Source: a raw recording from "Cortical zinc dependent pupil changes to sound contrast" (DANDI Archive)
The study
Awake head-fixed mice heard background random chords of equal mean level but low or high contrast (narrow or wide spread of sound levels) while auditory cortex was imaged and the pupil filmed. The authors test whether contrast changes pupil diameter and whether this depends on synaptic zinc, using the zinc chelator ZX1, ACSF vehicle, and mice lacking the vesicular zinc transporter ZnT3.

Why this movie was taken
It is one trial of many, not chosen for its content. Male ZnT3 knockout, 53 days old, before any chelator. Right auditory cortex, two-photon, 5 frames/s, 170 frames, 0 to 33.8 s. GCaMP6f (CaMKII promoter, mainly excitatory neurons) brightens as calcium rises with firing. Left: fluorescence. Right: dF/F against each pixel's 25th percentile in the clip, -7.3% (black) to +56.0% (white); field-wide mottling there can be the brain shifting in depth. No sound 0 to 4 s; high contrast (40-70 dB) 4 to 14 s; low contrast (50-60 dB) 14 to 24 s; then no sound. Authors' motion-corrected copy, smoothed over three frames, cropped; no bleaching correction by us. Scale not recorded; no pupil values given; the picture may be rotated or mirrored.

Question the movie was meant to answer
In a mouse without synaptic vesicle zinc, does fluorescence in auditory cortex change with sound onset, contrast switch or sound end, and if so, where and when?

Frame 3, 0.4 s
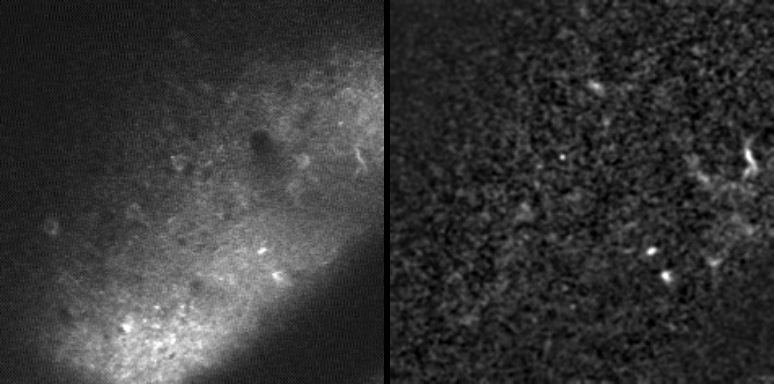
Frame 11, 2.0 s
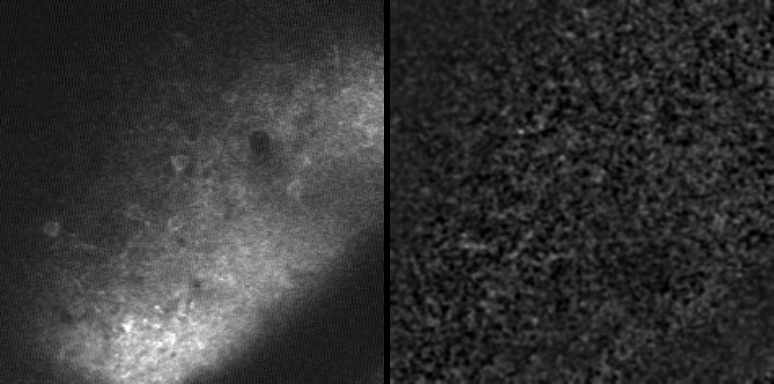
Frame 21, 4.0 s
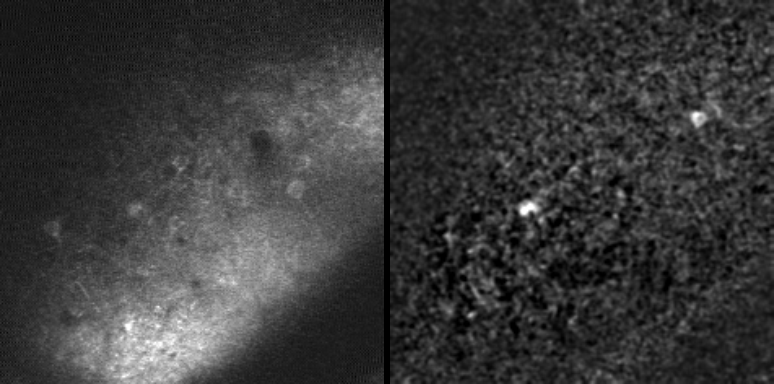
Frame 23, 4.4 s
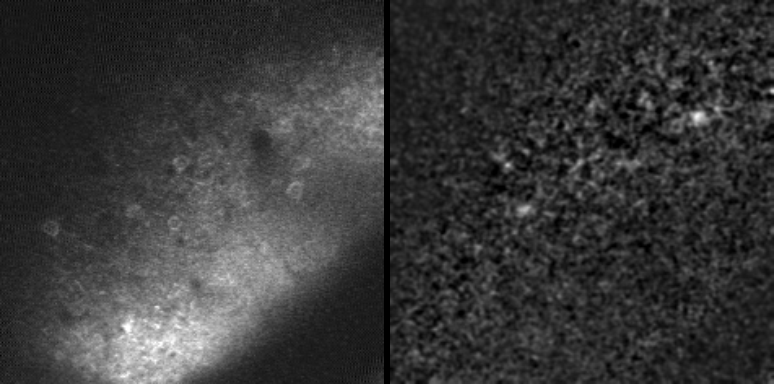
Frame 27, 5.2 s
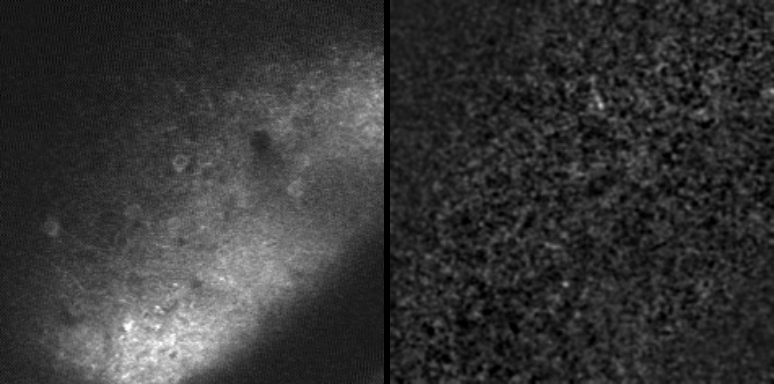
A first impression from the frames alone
A bouton- or spine-sized site that is active mostly in silence. Seen in the sampled frames: a pinpoint at nearly one position is visible at 0.4, 0.8, 1.8 and 2.8 s, is not evident from 3.8 to 21.2 s, returns at 22.2 s, and is visible again at 25.0, 26.0, 27.0, 27.4, 28.8 and 29.8 s. The notes treat it only as a brief event near 22 s. Inference: it could be an input or axon suppressed by sound, or one linked to internal state. Its lone appearance late in low contrast would fit suppression that wanes. Because it lies against a soma, a small depth change that exposes a bright bit of cytoplasm is a serious alternative.

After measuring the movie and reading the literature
A tiny spot beside a neuron, brighter in silence
In one trial, a tiny spot against a nerve cell body in mouse auditory cortex brightened in four bouts, three of them while no sound played, which is too few to show that sound controls it.

Boutons and spines in awake cortex show calcium events without any stimulus. The question was whether one such point, lying against a neuron's cell body, is active specifically in silence. The decisive tests, repeated trials of this field and a depth stack, cannot be run here, and the corrected tests that can be run do not support a silence effect.

The point is real: one fixed position on the corner of a ring-shaped soma, 2-2.5 raw pixels wide, rising from about 240 to 413 raw units. It exceeded a site-to-surround ratio of 1.2 in 95% of frames before sound, 4% in high contrast, 20% in low contrast and 78% after sound. Of four bouts, three fell in silence. The first was fading from 1.6 s, before sound began, and another began and ended while low-contrast sound played. The bright dot in frame 1 is a different place.

Uncovering of bright cytoplasm by a depth change is less likely but not excluded. In three of three comparisons the rest of the soma stayed within 7 units when the point rose by 45-103, and nearby structure could not predict its fast changes (r=-0.02), though the same test worked elsewhere. The difference survives removal of disturbed frames. Against this reading, subtracting five field-wide components abolishes the difference (p=0.38), and one rise, at 24.0-24.2 s, coincides with a field disturbance. Those components have almost no predictive value in held-out blocks, so the subtraction may simply absorb a slow trend.

Whether sound suppresses the point cannot be decided. Its own shift test gives p=0.006, but correcting for choice among 30 active sites gives 0.17, leaving out the first three seconds gives 0.11, and comparing only low contrast with late silence gives 0.24. Five other sites lean to silence with a similar slow course but little shared fast activity, as a slow internal state might produce. None of five other movies, from other mice, shows a class-level silence preference.

Processing could not plausibly create the point: three-frame smoothing blurs its timing, and percentile scaling sets the display, but it is visible in the fluorescence panel and no random point of 1000 matches it. A single optical plane and motion correction do leave drift open, and taking one trial leaves chance open.

The record does not mention such sites; the paper was not available. Spontaneous single-spine events in mouse auditory cortex (PMC5928246) and sound-suppressed neurons in rat (PMC2214813) are in print. What is left as new is an unproven epoch preference of one site.

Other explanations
1. Slow depth or position drift exposing a bright bit of soma or neurite: about 0.17. For: in-sample removal of 5 field components abolishes the epoch difference; those components explain 56% of the trace; local slow prediction r=0.55, far fast prediction 0.19; frame 1, with the site dark, shows the soma differently placed; the site rises to 1.41 at 24.2 s just as the field is disturbed, and falls during the 3.8-4.2 s disturbance. Against: rest of soma unchanged; local fast prediction zero; block-cross-validated R2 of the field components is about zero (0.09, -0.01, -0.04; r 0.40-0.42), so the in-sample fit may be slow-trend overfitting; r with image similarity 0.01; main peaks at 1.6, 21.8, 25.8 and 28.8 s are outside disturbed frames.
2. Slow internal state shared by sites: about 0.15. For: (101,292), (181,258), (73,235), (80,339) and (114,211) also lean to silence, slow r 0.42-0.52. Against: fast r only 0.04-0.28; field-mean p=0.088. No pupil values.
3. True suppression by sound: about 0.07. For: 4% of high-contrast frames above 1.2. Against: fall before onset, 1 of 4 bouts wholly within sound, the corrected tests above.
4. Shot noise or display effect: under 0.01 (raw change over many frames; random points).

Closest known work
Nearest opened: PMC5928246 (passages): spontaneous and sound-evoked calcium events in single spines and local dendrites of awake mouse auditory cortex. Same: synapse-sized spontaneous events. Differs: sparse single-cell OGB-1 labelling, identified spines; no claim of silence preference in the passages read.
PMC2214813 (passages): unanesthetised rat auditory cortex neurons, some with background activity suppressed by tones. Same: the proposed response type. Differs: somatic spikes, 100 ms tones.
PMC5614559 (title and opening only): calcium imaging of thalamic axons in mouse auditory cortex; about frequency tuning.
PMC5876454 (title and opening only): synaptic zinc changes gain of sound responses; not single sites.
Left as new: only a possible silence preference of one perisomatic site, unproven.

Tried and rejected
Sister boutons: (183,305) and (176,175) correlate with the site (0.73 and 0.60; high-passed ring-normalised 0.41 and 0.47), but their modulation is small and noisy and partly slow, so a shared axon is not established. Block similarity showed no clear return of the pre-sound local pattern after sound (pre-post 0.961/0.949 v pre-high 0.954/0.955). Per-site counts (8 of 30 silence, 7 of 30 sound at p<0.05) were replaced by common-shift tests because sites are not independent; in this movie 7 sites pass a difference of 0.7 sd, p=0.41, and the strongest-site p is 0.059. My first draft said field movements coincide with dips of the spot; a check shows one coincides with a rise at 24.0-24.2 s, so that is withdrawn. A local phase-correlation test failed on a library argument and was replaced by pattern comparison.

